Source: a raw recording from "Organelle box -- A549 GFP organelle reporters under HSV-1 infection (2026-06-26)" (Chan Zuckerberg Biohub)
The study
Live human A549 lung adenocarcinoma cells, each well carrying one GFP-tagged organelle marker, are left uninfected or given mCherry-tagged herpes simplex virus 1 (MOI 3) and imaged on a spinning-disk confocal.

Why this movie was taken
It is one of 9 uninfected control fields (well A2) for the chromatin marker, to compare with 32 infected fields (wells B2, C2); it was not chosen for what it shows. Top left: GFP-tagged H2BC21 (chromatin), the archive's maximum projection, which may not span the cells' whole depth. Top right: label-free phase reconstructed from brightfield, one plane. Bottom left: virus mCherry channel, which reports infected cells, one plane. Bottom right: Hoechst (DNA), one plane. No virus was added here; the 7 frames are at 0, 3, 6, 9, 12, 15 and 18 h after virus was added to the infected wells. 0.352 µm per pixel. Cells can move, divide or detach unseen between frames. Fluorescence is shown with gamma 0.7 and fixed contrast; the brightest parts can saturate. Bleaching, drift and focus are uncorrected. Fields of one well may overlap and are not independent replicates.

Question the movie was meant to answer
Without virus, what do the chromatin marker, DNA stain, cell shape and mCherry channel look like over 18 h, and does anything change?

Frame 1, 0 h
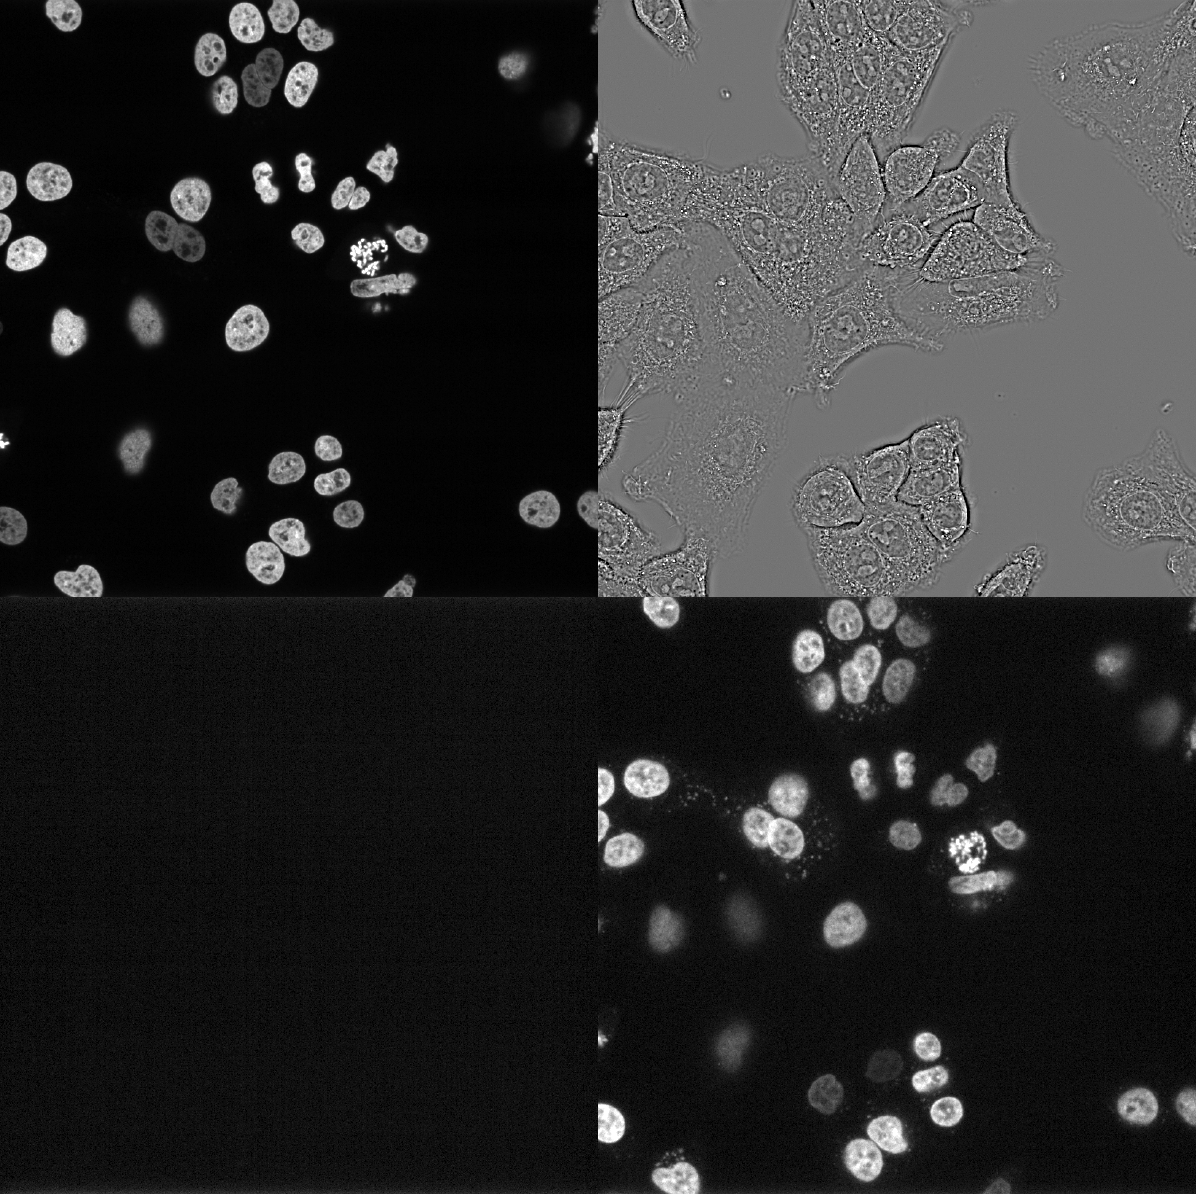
These A549 lung carcinoma cells carry GFP on the core histone H2BC21, which is built into nucleosomes, so the marker follows how chromatin is packed, while Hoechst binds the DNA itself. In infected cells, HSV-1 is known to build replication compartments in the nucleus and push host chromatin toward its edge (PMC5378911). This uninfected field shows what nuclei do without that pressure, through growth, migration and division.

At 0 h the cells are attached, some thinly spread and others packed into islands with sharp borders. Most are in interphase: H2B fills the nuclei as a fine mesh of denser and looser chromatin, leaving dark holes that are probably nucleoli, several matching dense bodies in phase. One cell in the central island has compacted its chromatin into many separate bright bodies in both H2B and Hoechst, most likely chromosomes in late prophase or prometaphase; apoptotic fragmentation is less likely but needs later frames to exclude. Condensed chromatin also shows in cells cut by the left and right edges. Neighbours of the central cell include lobed and pinched nuclei, and small DNA bodies lie beside an elongated one, suggesting the nuclear irregularity common in cancer lines. Two touching pairs, one in the upper island and one in the central, stain well with Hoechst but carry only about a third of the typical H2B signal, so tagged histone expression varies between cells. The mCherry channel shows no cellular signal, as expected without virus.

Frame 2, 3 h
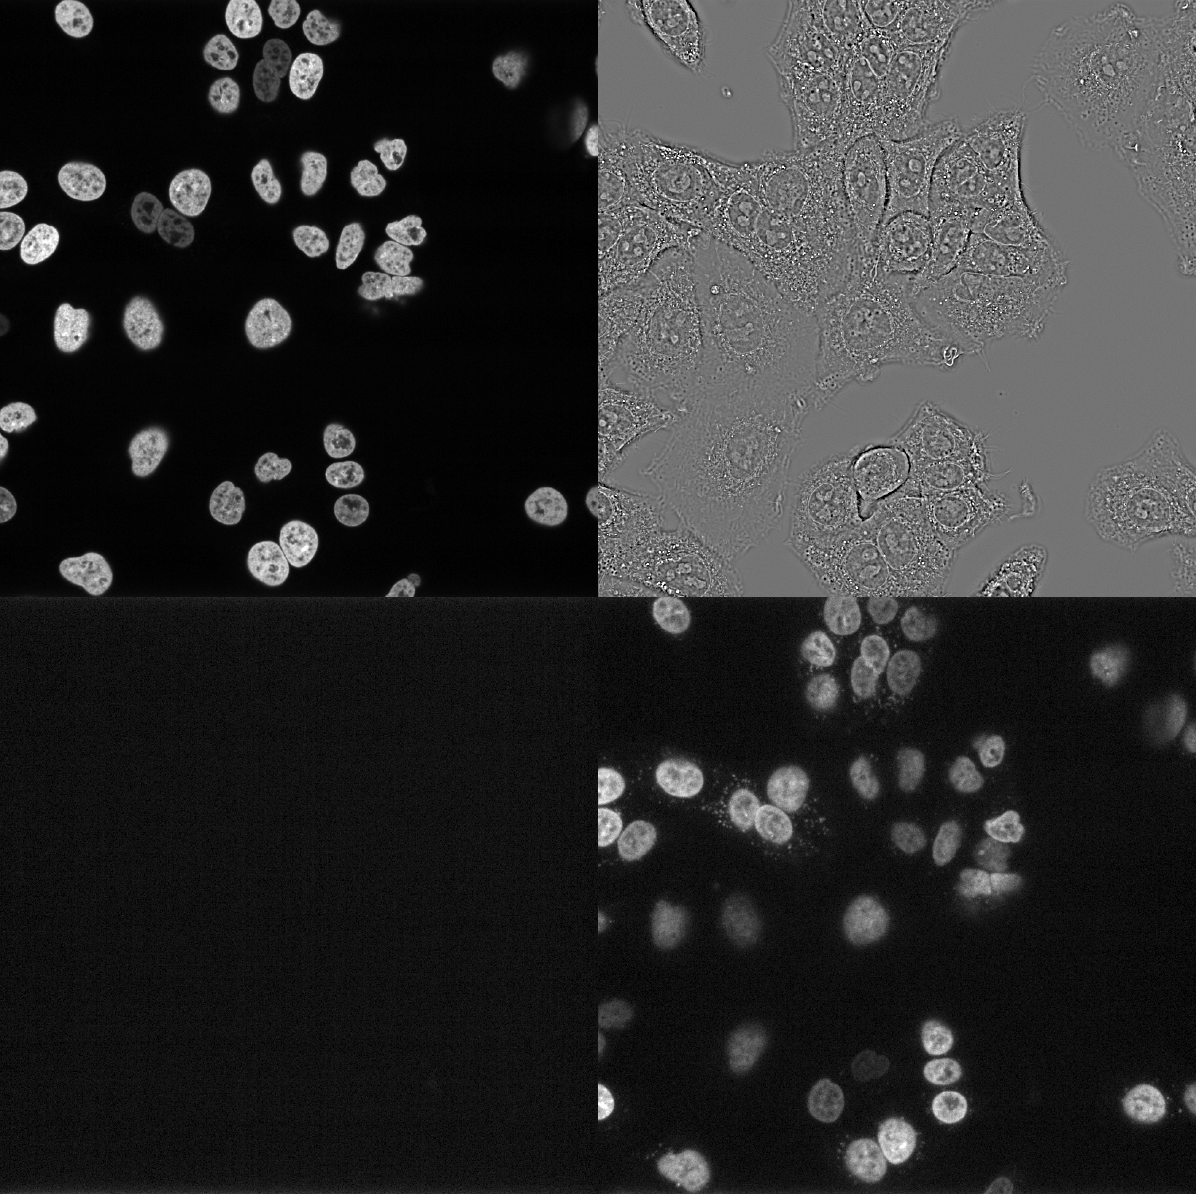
The dividing cell in the central island has most likely finished mitosis. Its separate chromosome bodies are gone, and the island now holds one more nucleus than before. Two ordinary-sized nuclei flank the old site, probably the daughters, each with H2B back in an interphase mesh. This supports the prophase or prometaphase reading over apoptosis, although anaphase itself fell between frames. At the left edge, condensed chromatin has likewise given way to interphase nuclei, probably a second division.

Nuclear shape is also changing without virus. Several waisted or two-lobed nuclei in the central island are fuller and smoother, so some of those pinches were reversible, perhaps set by crowding or cytoskeletal load. The elongated nucleus, however, is now deeply notched, with faint bodies still beside it. In the lower island, one cell has drawn into a compact, sharply bordered shape around a smaller, indented nucleus, but its chromatin has not condensed. The H2B-dim pair remains dim, and mCherry is still blank.

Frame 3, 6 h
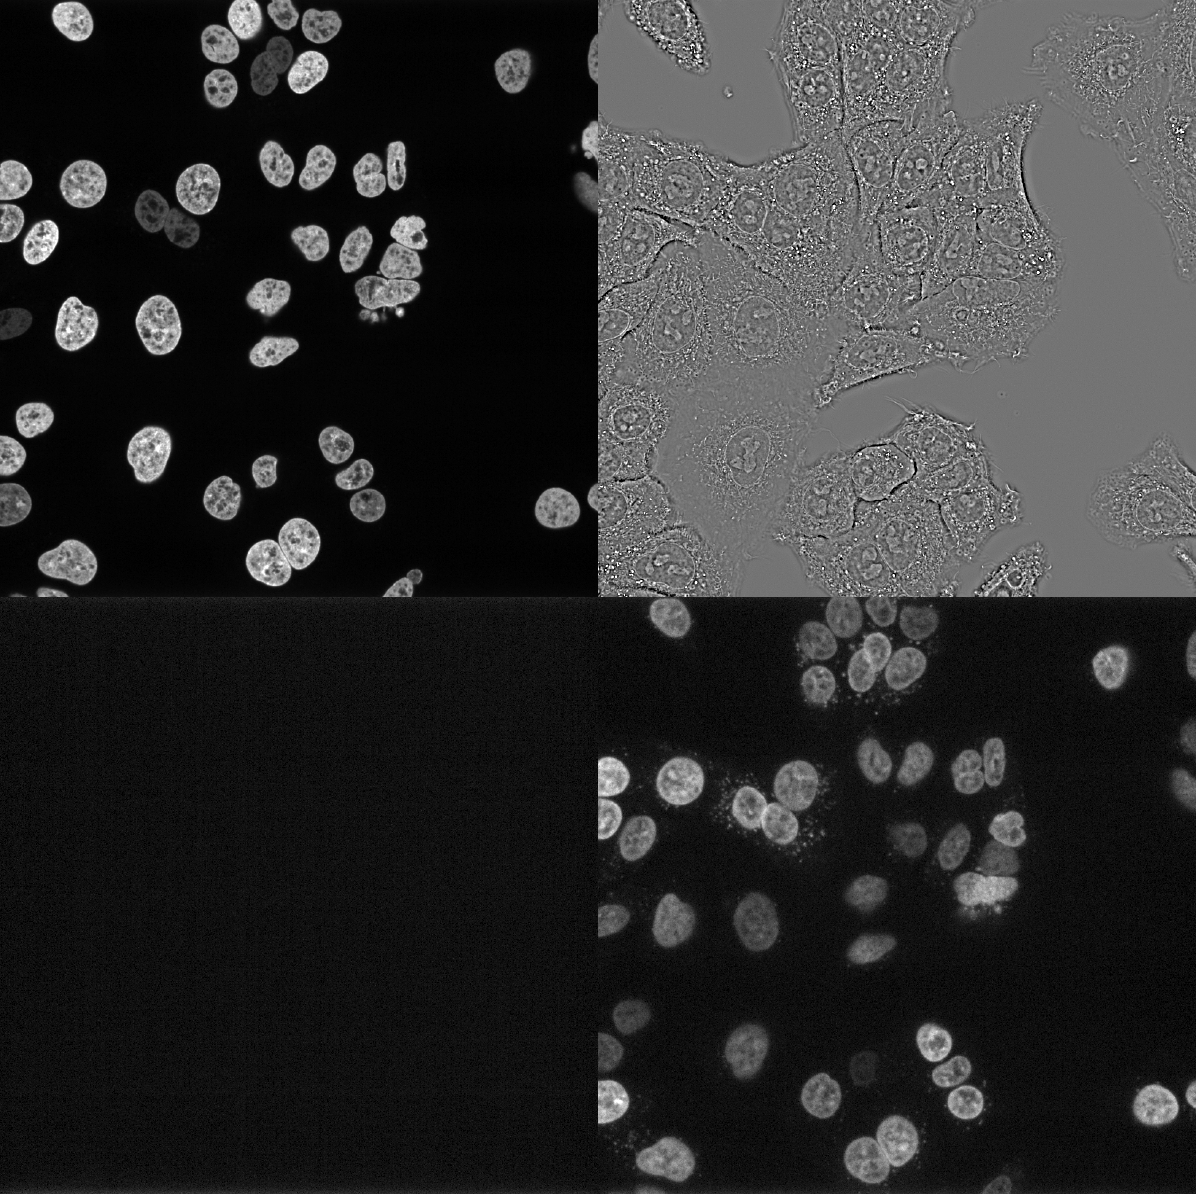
Another cell has divided. The large, round nucleus at the lower edge of the central island is replaced by two smaller ones lying apart, and phase shows two cells there, one still in the island and one stretched along its free edge. Both already show an interphase H2B mesh, so mitosis, chromatin decondensation and respreading probably all fit within these 3 h.

The elongated nucleus now looks less deeply notched, so that indentation was partly reversible or exaggerated by softer focus at 3 h. The bodies beside it are clearer in both H2B and Hoechst, making them chromatin-containing, probably micronuclei or nuclear fragments. In the lower island, the compact cell's nucleus is smaller with one concave face, as if something, perhaps a vacuole, presses on it; its chromatin remains uncondensed, arguing against mitotic entry.

Elsewhere, sharper chromatin texture is at least partly focus. Hoechst puncta persist around some nuclei, possibly dye in lysosomes or mitochondrial DNA, and mCherry remains blank.

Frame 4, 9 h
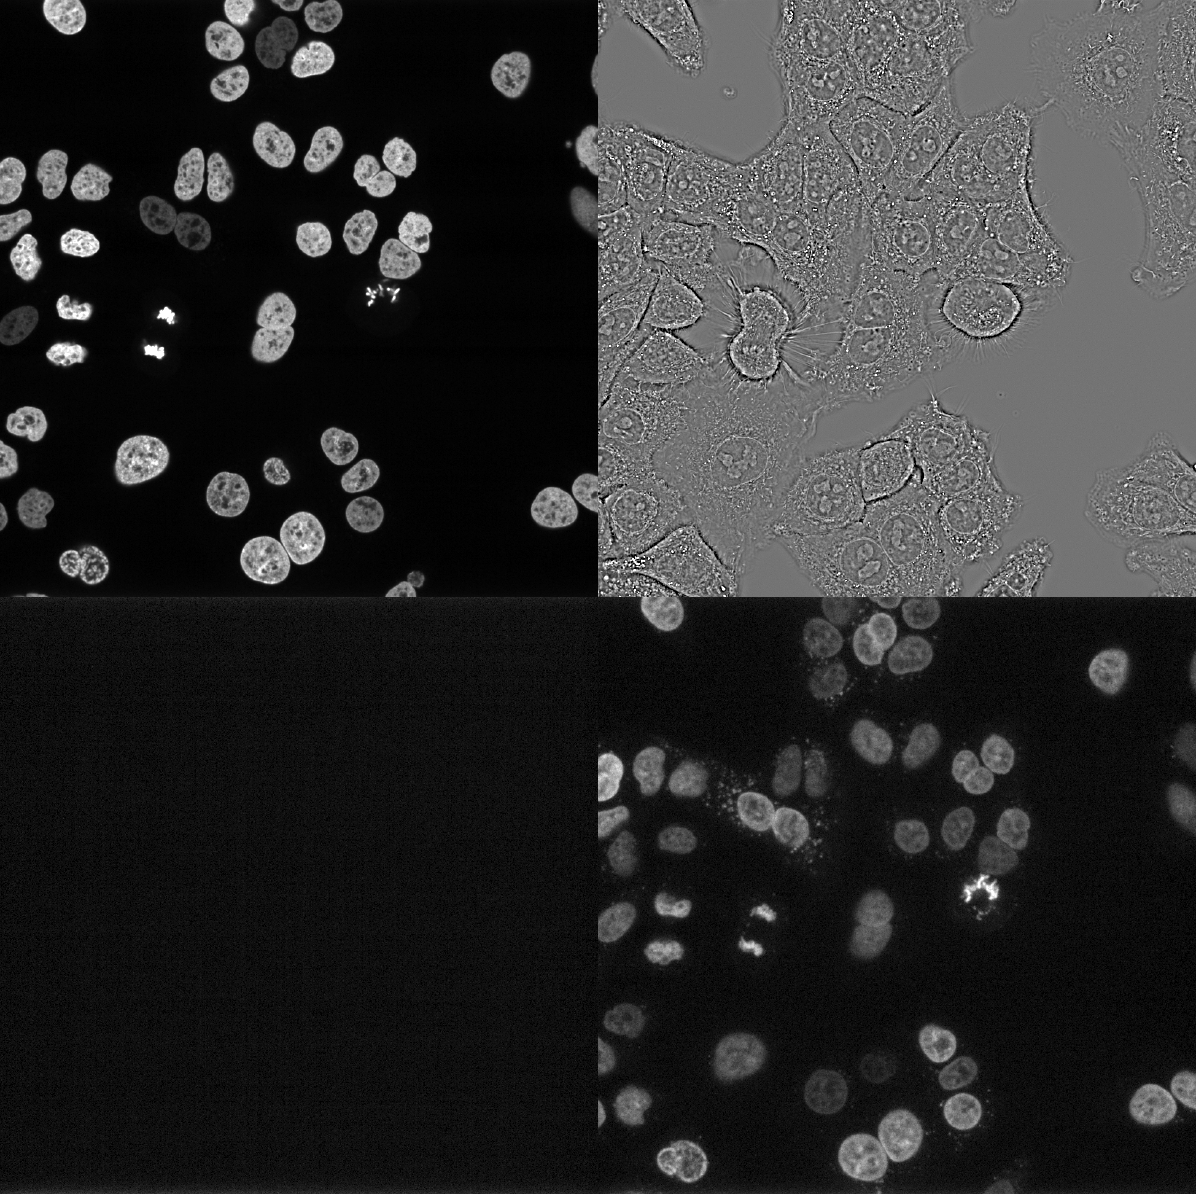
Mitosis has become frequent on the central island's left side, and different cells show successive stages. One large nucleus has become two compact chromosome sets about 13 µm apart, in late anaphase or telophase, and its rounded cell is waisted by the cytokinetic furrow, with retraction fibres still tethering it to the substrate. Beside it, two small nuclei with dense H2B in separate, angular cells are probably fresh daughters; three other nuclei nearby have likely also been replaced by pairs.

The notched nucleus with attendant bodies has entered mitosis. Its cell has rounded and its chromosomes form an open ring in Hoechst, suggesting prometaphase; the outlying pieces could be uncongressed chromosomes or former micronuclei. A lobed nucleus in the lower left has coarse, thread-like H2B, Hoechst gathered along its rim and no nucleoli left in phase, probably prophase. Condensing chromosomes against the envelope can therefore put chromatin at the rim without virus.

The two nuclei I assigned to separate daughters at 6 h now press together. The phase-bright line between them spans only their contact, and the cell border seen at 6 h is not evident, so failed cytokinesis is possible, as is overlap. The compact cell's nucleus remains small and uncondensed. mCherry remains blank.

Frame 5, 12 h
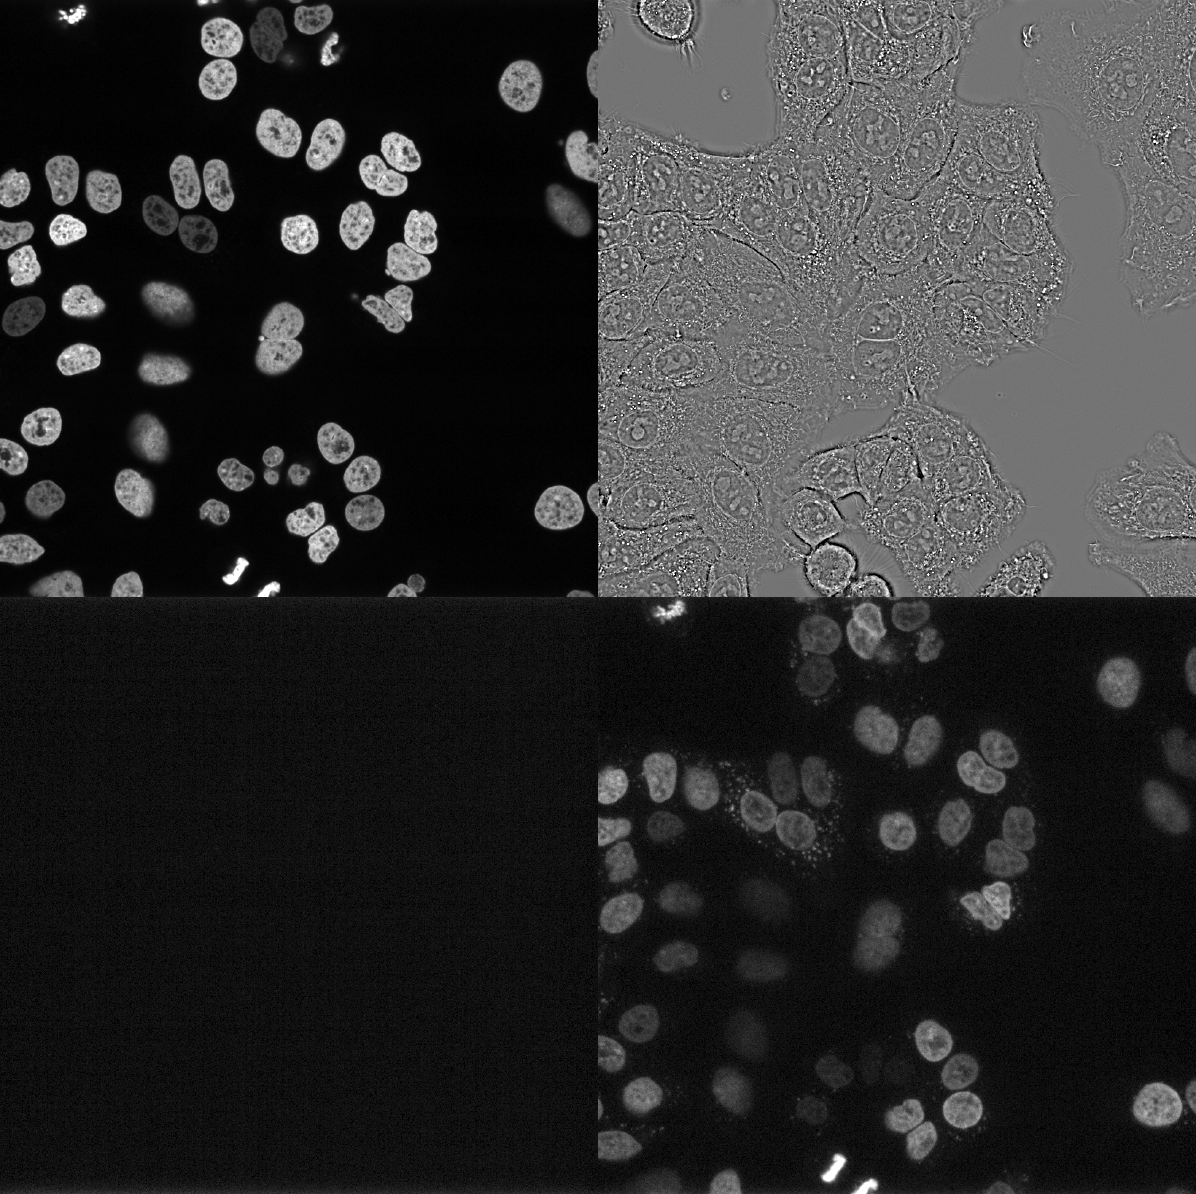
Mitosis has now spread across the field. The anaphase or telophase cell has produced two well-separated nuclei with loosened chromatin, its daughters have respread, and the retraction fibres are gone. Their smooth H2B texture is probably focus. The very large, spread cell below them now has two nuclei with a border between them, so it probably divided too. Only interphase nuclei remain around the site of the probable prophase nucleus.

The prometaphase cell has exited as two angular nuclei pressed flat together. A small H2B body remains beside them, consistent with a chromosome fragment left out again as a micronucleus.

The lower island is dividing heavily. Two smaller nuclei replace one big nucleus of the touching pair. The other has probably become the parallel dense bars, about 14 µm apart, in two touching rounded cells, most likely sister sets in late anaphase or telophase. The large nucleus beside the compact cell is now two small ones in separate cells. A new border also splits the compact cell into two wedge-shaped cells with small, Hoechst-dim nuclei, one probably pinched into two H2B lobes, so it probably divided as well. In the upper island, a dense crescent and a blurred partner replace one nucleus, probably new daughters. The isolated upper-left cell has rounded up with condensed chromosomes. mCherry remains blank.

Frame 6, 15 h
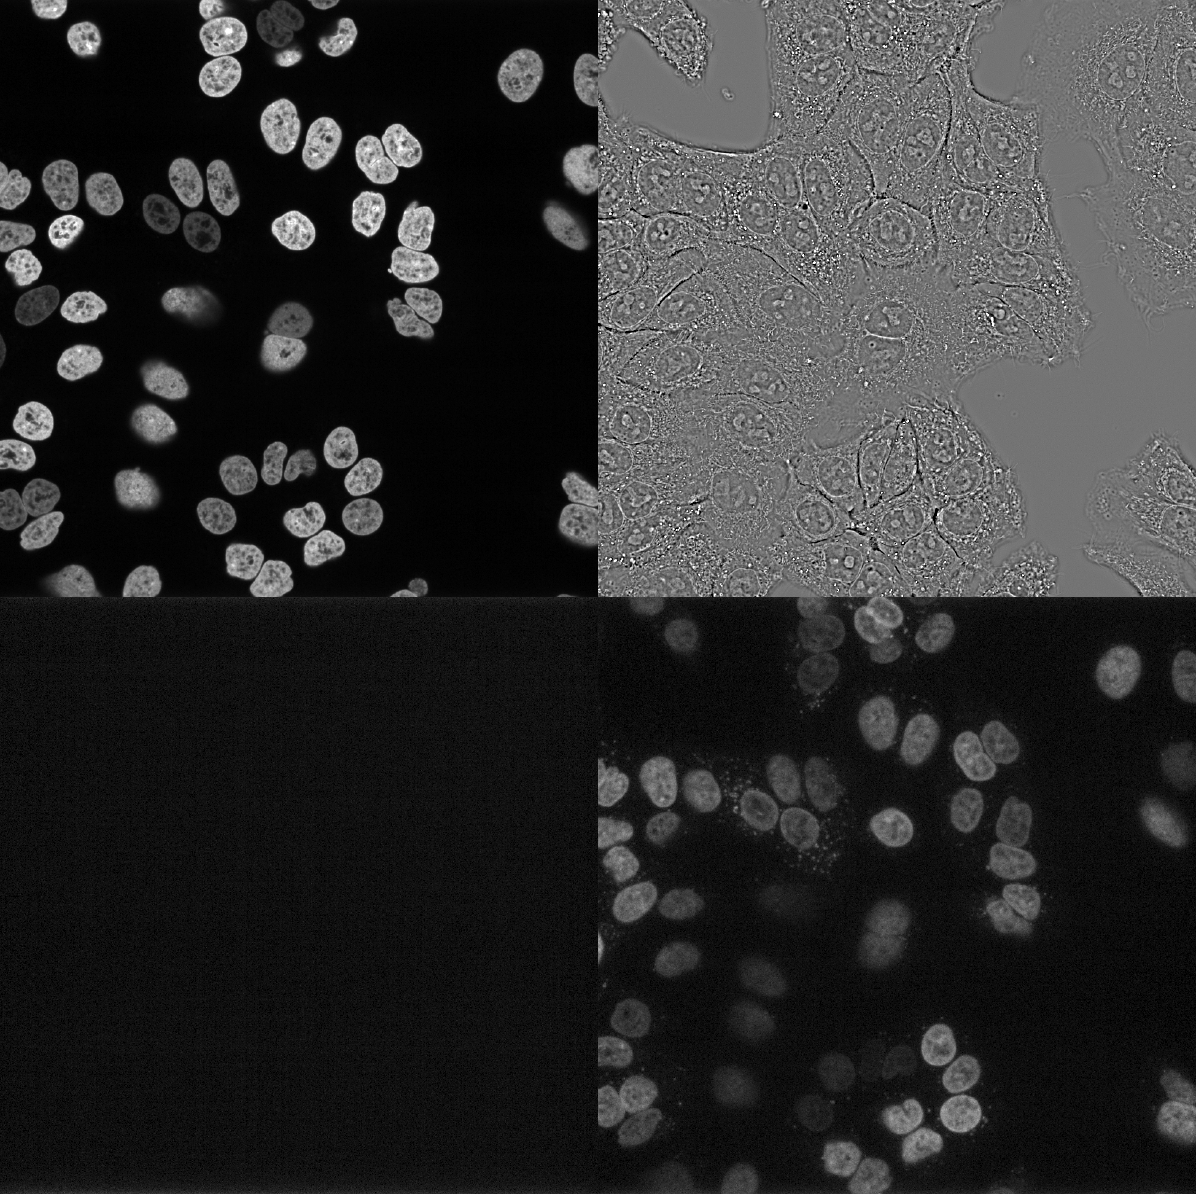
The burst of mitosis has subsided into G1 recovery: no condensed chromosomes are visible now, and recent daughters are decondensing, enlarging and respreading. The isolated upper-left cell, rounded at 12 h, is flatter again, with two interphase nuclei where its condensed chromosomes lay. The dense bars in the lower island have become two adjoining interphase nuclei, as expected for sister chromosome sets. In the upper island, the crescent nucleus and its partner have both loosened.

In the lower island, the small Hoechst-dim nuclei have swollen, two of them from roughly 85 and 120 to 150 and 160 µm², probably as protein import and chromatin loosening expand them. The compact cell's probable daughters now each show a single nucleus, one kidney-shaped, and the cells nearby have closed the gap in the island.

The former prometaphase cell's daughter nuclei have enlarged, though one remains lobed; their outlying body is no longer distinct. The abutting pair still lacks a clear border, keeping failed cytokinesis possible, but its upper nucleus and the small body beside it have lost about half or more of their H2B signal since 12 h while the lower nucleus has not. Hoechst shows no matching loss, so a depth change in the GFP projection is a likelier cause than real histone loss. The central island's free edge has advanced, and mCherry stays blank.

